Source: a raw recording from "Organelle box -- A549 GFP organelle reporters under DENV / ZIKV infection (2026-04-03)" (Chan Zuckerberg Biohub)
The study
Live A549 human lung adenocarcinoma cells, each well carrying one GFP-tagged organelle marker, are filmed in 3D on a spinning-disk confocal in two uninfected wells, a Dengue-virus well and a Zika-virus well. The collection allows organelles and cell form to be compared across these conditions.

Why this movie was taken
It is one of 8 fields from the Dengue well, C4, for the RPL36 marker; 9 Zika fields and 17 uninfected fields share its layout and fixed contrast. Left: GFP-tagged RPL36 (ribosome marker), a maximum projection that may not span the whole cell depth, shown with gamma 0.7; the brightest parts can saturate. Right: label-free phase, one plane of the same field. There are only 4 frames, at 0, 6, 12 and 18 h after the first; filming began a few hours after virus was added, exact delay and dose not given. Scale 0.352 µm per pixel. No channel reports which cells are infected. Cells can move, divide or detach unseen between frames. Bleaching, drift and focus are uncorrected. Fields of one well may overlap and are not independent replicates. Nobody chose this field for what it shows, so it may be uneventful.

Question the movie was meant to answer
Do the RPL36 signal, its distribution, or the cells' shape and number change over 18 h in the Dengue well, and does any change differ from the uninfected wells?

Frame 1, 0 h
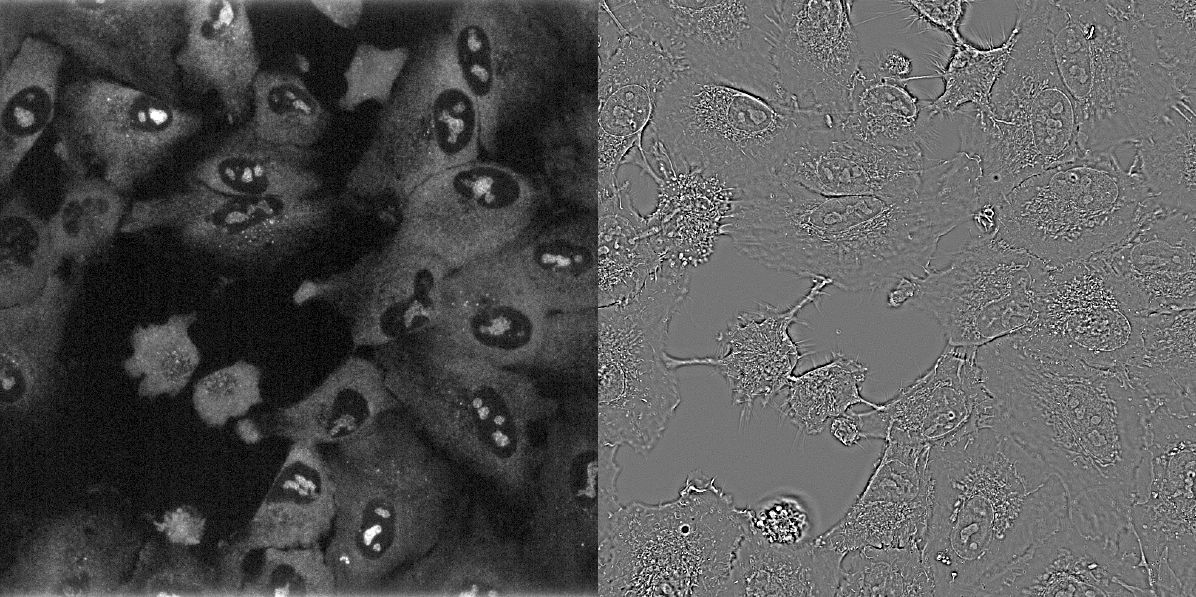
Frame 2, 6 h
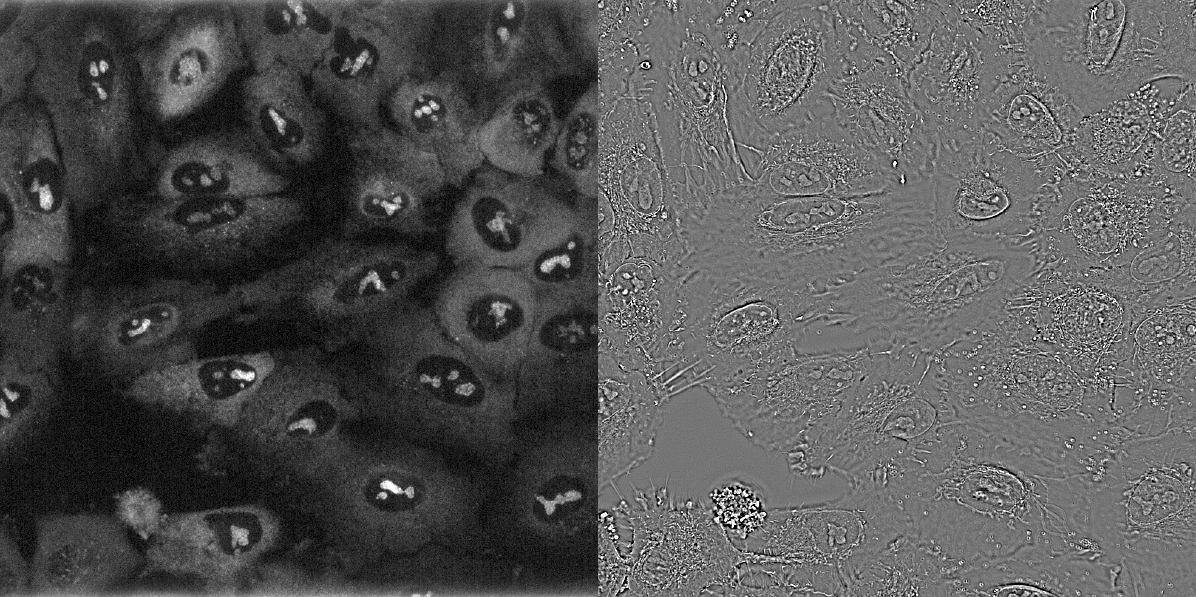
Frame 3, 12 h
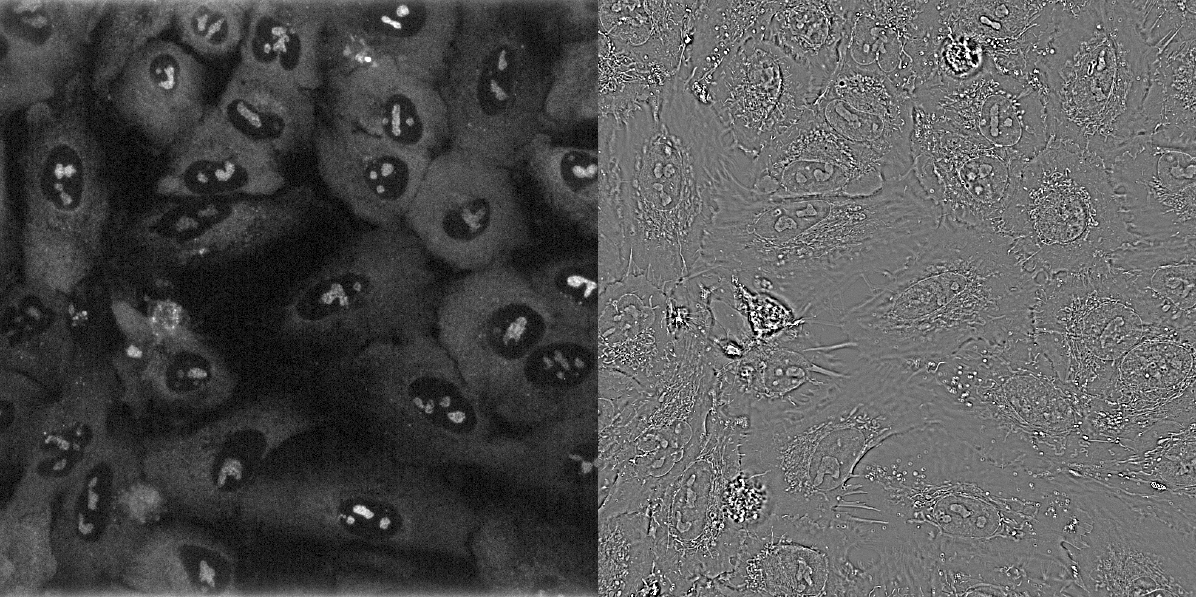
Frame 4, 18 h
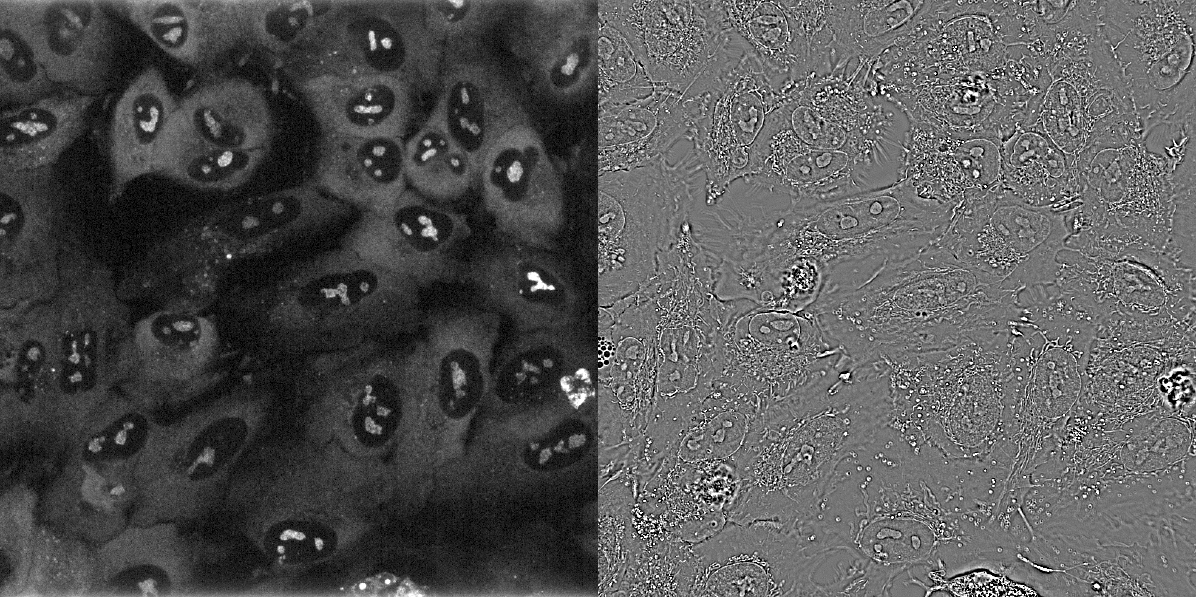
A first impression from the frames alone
One cell shows dim nucleoli that become small and round, with RPL36 puncta outside its nucleus. Seen: the cell keeps dimmer nucleoli than its neighbours and has extranuclear puncta at 0 h. By 18 h its two lobed nucleoli are two smaller, rounder bodies, and puncta are scattered through thin cytoplasm. The former partner keeps bright, lobed nucleoli, so bleaching alone does not explain this. Established: nucleoli round up and condense when RNA polymerase I is inhibited. Inference: this single cell may be lowering rRNA synthesis, perhaps while moving ribosomes or tagged protein into lysosomes or aggregates. Infection is one possible cause, but the dimness is already present at the first frame. Nuclear tilt, depth or low tag expression could mimic part of it.

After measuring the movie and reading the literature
One faint cell's nucleoli become rounder
One weakly glowing cell in the dengue well changed its two irregular nucleoli into two rounder ones over 18 hours, but its bright neighbour's nucleoli also ended round, and dim nucleoli and similar specks are about as common in uninfected fields.

First, what could not be tested. New rRNA, infection and lysosomes are unmarked, so no cause is shown. Tracking uninfected cells for the same change gave 3 candidates in 28 steps, none clean when viewed. This report concerns one cell in one movie.

That cell's nucleoli do round. Irregular at 0 h, they are two compact bodies at 18 h: form factor 0.41, 0.52, 0.70, 0.92 at half maximum, though the start depends on threshold. Phase shows the same shapes, so the GFP projection did not create the rounding. It could have affected brightness and area, since it may miss part of the cell's depth. Shrinkage is modest: 33.0 to 26.9 um2, after 40.3 at 12 h, and only 25.9 to 23.2 at a stricter threshold.

The nucleoli are dim, and bleaching does not explain it. The cytoplasm is dim too, at the 0th to 8th percentile of uninfected cells, and the nucleolus-to-cytoplasm ratio is 47th, 11th, 19th and 73rd percentile. Low expression or thinness is my inference, and it is incomplete: at 6 and 12 h these nucleoli are dimmer than all 9 and all 7 uninfected nuclei with similarly dim cytoplasm.

The claimed contrast with the partner is wrong. Its nucleoli are compact at 0 h, lobed at 12 h and round at 18 h (0.86, 0.88, 0.68, 0.96). Puncta are present but do not increase, and their identity is unknown.

In uninfected fields the separate features are as common: dim 13/174 against 9/132 Dengue nucleus-frames (three are this cell), round 23/174 against 13/132, puncta 50/174 against 35/132. Dim plus round is rare in both, 2/174 and 2/132. Very round nucleoli at 18 h are 2/56 uninfected and 6/56 Dengue, which goes against my reading but is not significant (p = 0.27). These frames are not independent.

Pol I inhibition rounds nucleoli in 15-20 minutes, but untreated cells already vary, and normal nucleoli take hours to round after fusing. Zika infection and Dengue capsid disrupt nucleoli in neural cells; nothing here identifies this cell as infected. No paper for the dataset was found.

Verdict: rounding and dimness are real; the partner contrast is wrong; lower rRNA synthesis or infection is unsupported. Ordinary variation is likeliest, at about 0.65. An EU pulse and an infection stain would decide.

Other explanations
1. Lower rRNA synthesis, not viral: about 0.15. For: Pol I inhibition gives compact round nucleoli; nucleoli dimmer than cytoplasm-matched cells at 6-12 h. Against: ratio ordinary at 0 and 18 h; the partner rounds equally. Needed test, EU incorporation, cannot be run.
2. Dengue-driven nucleolar stress: about 0.06. For: Dengue capsid overexpression and Zika infection disrupt nucleoli in neural cells; 6/56 vs 2/56 very round at 18 h, not significant. Against: dim at the first frame; dim 9/132 vs 13/174 uninfected, p = 1.0. Needed test, an infection stain, cannot be run.
3. Tilt, depth or focus as main cause: about 0.08. For: the maximum projection may miss part of the depth. Against: phase shows the same rounding. It may still contribute to brightness and area.
4. A different cell at 18 h: about 0.06. The 16 um move is unseen; dimness, puncta and neighbours agree.
5. Puncta as lysosomal turnover or aggregates, against autofluorescent granules: cannot be told; spot excess does not rise and is common in uninfected cells (50/174).
6. Bleaching: rejected.

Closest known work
Nearest opened: PMC9385865 (passages). Pol I inhibitor CX-5461 makes HeLa nucleoli small, compact and round in about 15-20 min; untreated cells already vary in shape. Same: shape change. Differs: drug, minutes, measured rRNA loss.
PMC6879204 (passages): human nucleoli behave like liquid drops and take hours to round up after fusing. Same: slow rounding without treatment. Differs: no dimness or puncta.
PMC5709411 (passages): Zika infection of neural cells lowers nucleolar NPM1 and territory; Dengue capsid overexpression in neurons causes ribosomal stress. Differs: cell type, marker, infection identified.
Not opened beyond the search opening: PMC13144362 (Ki-67 loss rounds nucleoli); PMC11103720 (ribophagy detection).
Left as new: only this one RPL36-GFP A549 example, with no tested cause.

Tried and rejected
Nuclear segmentations missed most nuclei or caught gaps and were dropped. Hand-seeded nucleolus measurement recovered most nuclei but missed one of T's two nucleoli at 18 h and can leak into cytoplasm, so hand ellipses were used for T and P. First puncta detector called every nucleus counted positive; replaced by positive-minus-negative spots, which find the visibly punctate uninfected cell (excess 30-37). One 12 h ellipse in a check was misplaced and corrected in a check. Uninfected tracking gave 3 of 28 candidate steps, none clean on viewing, so it is not used as support.

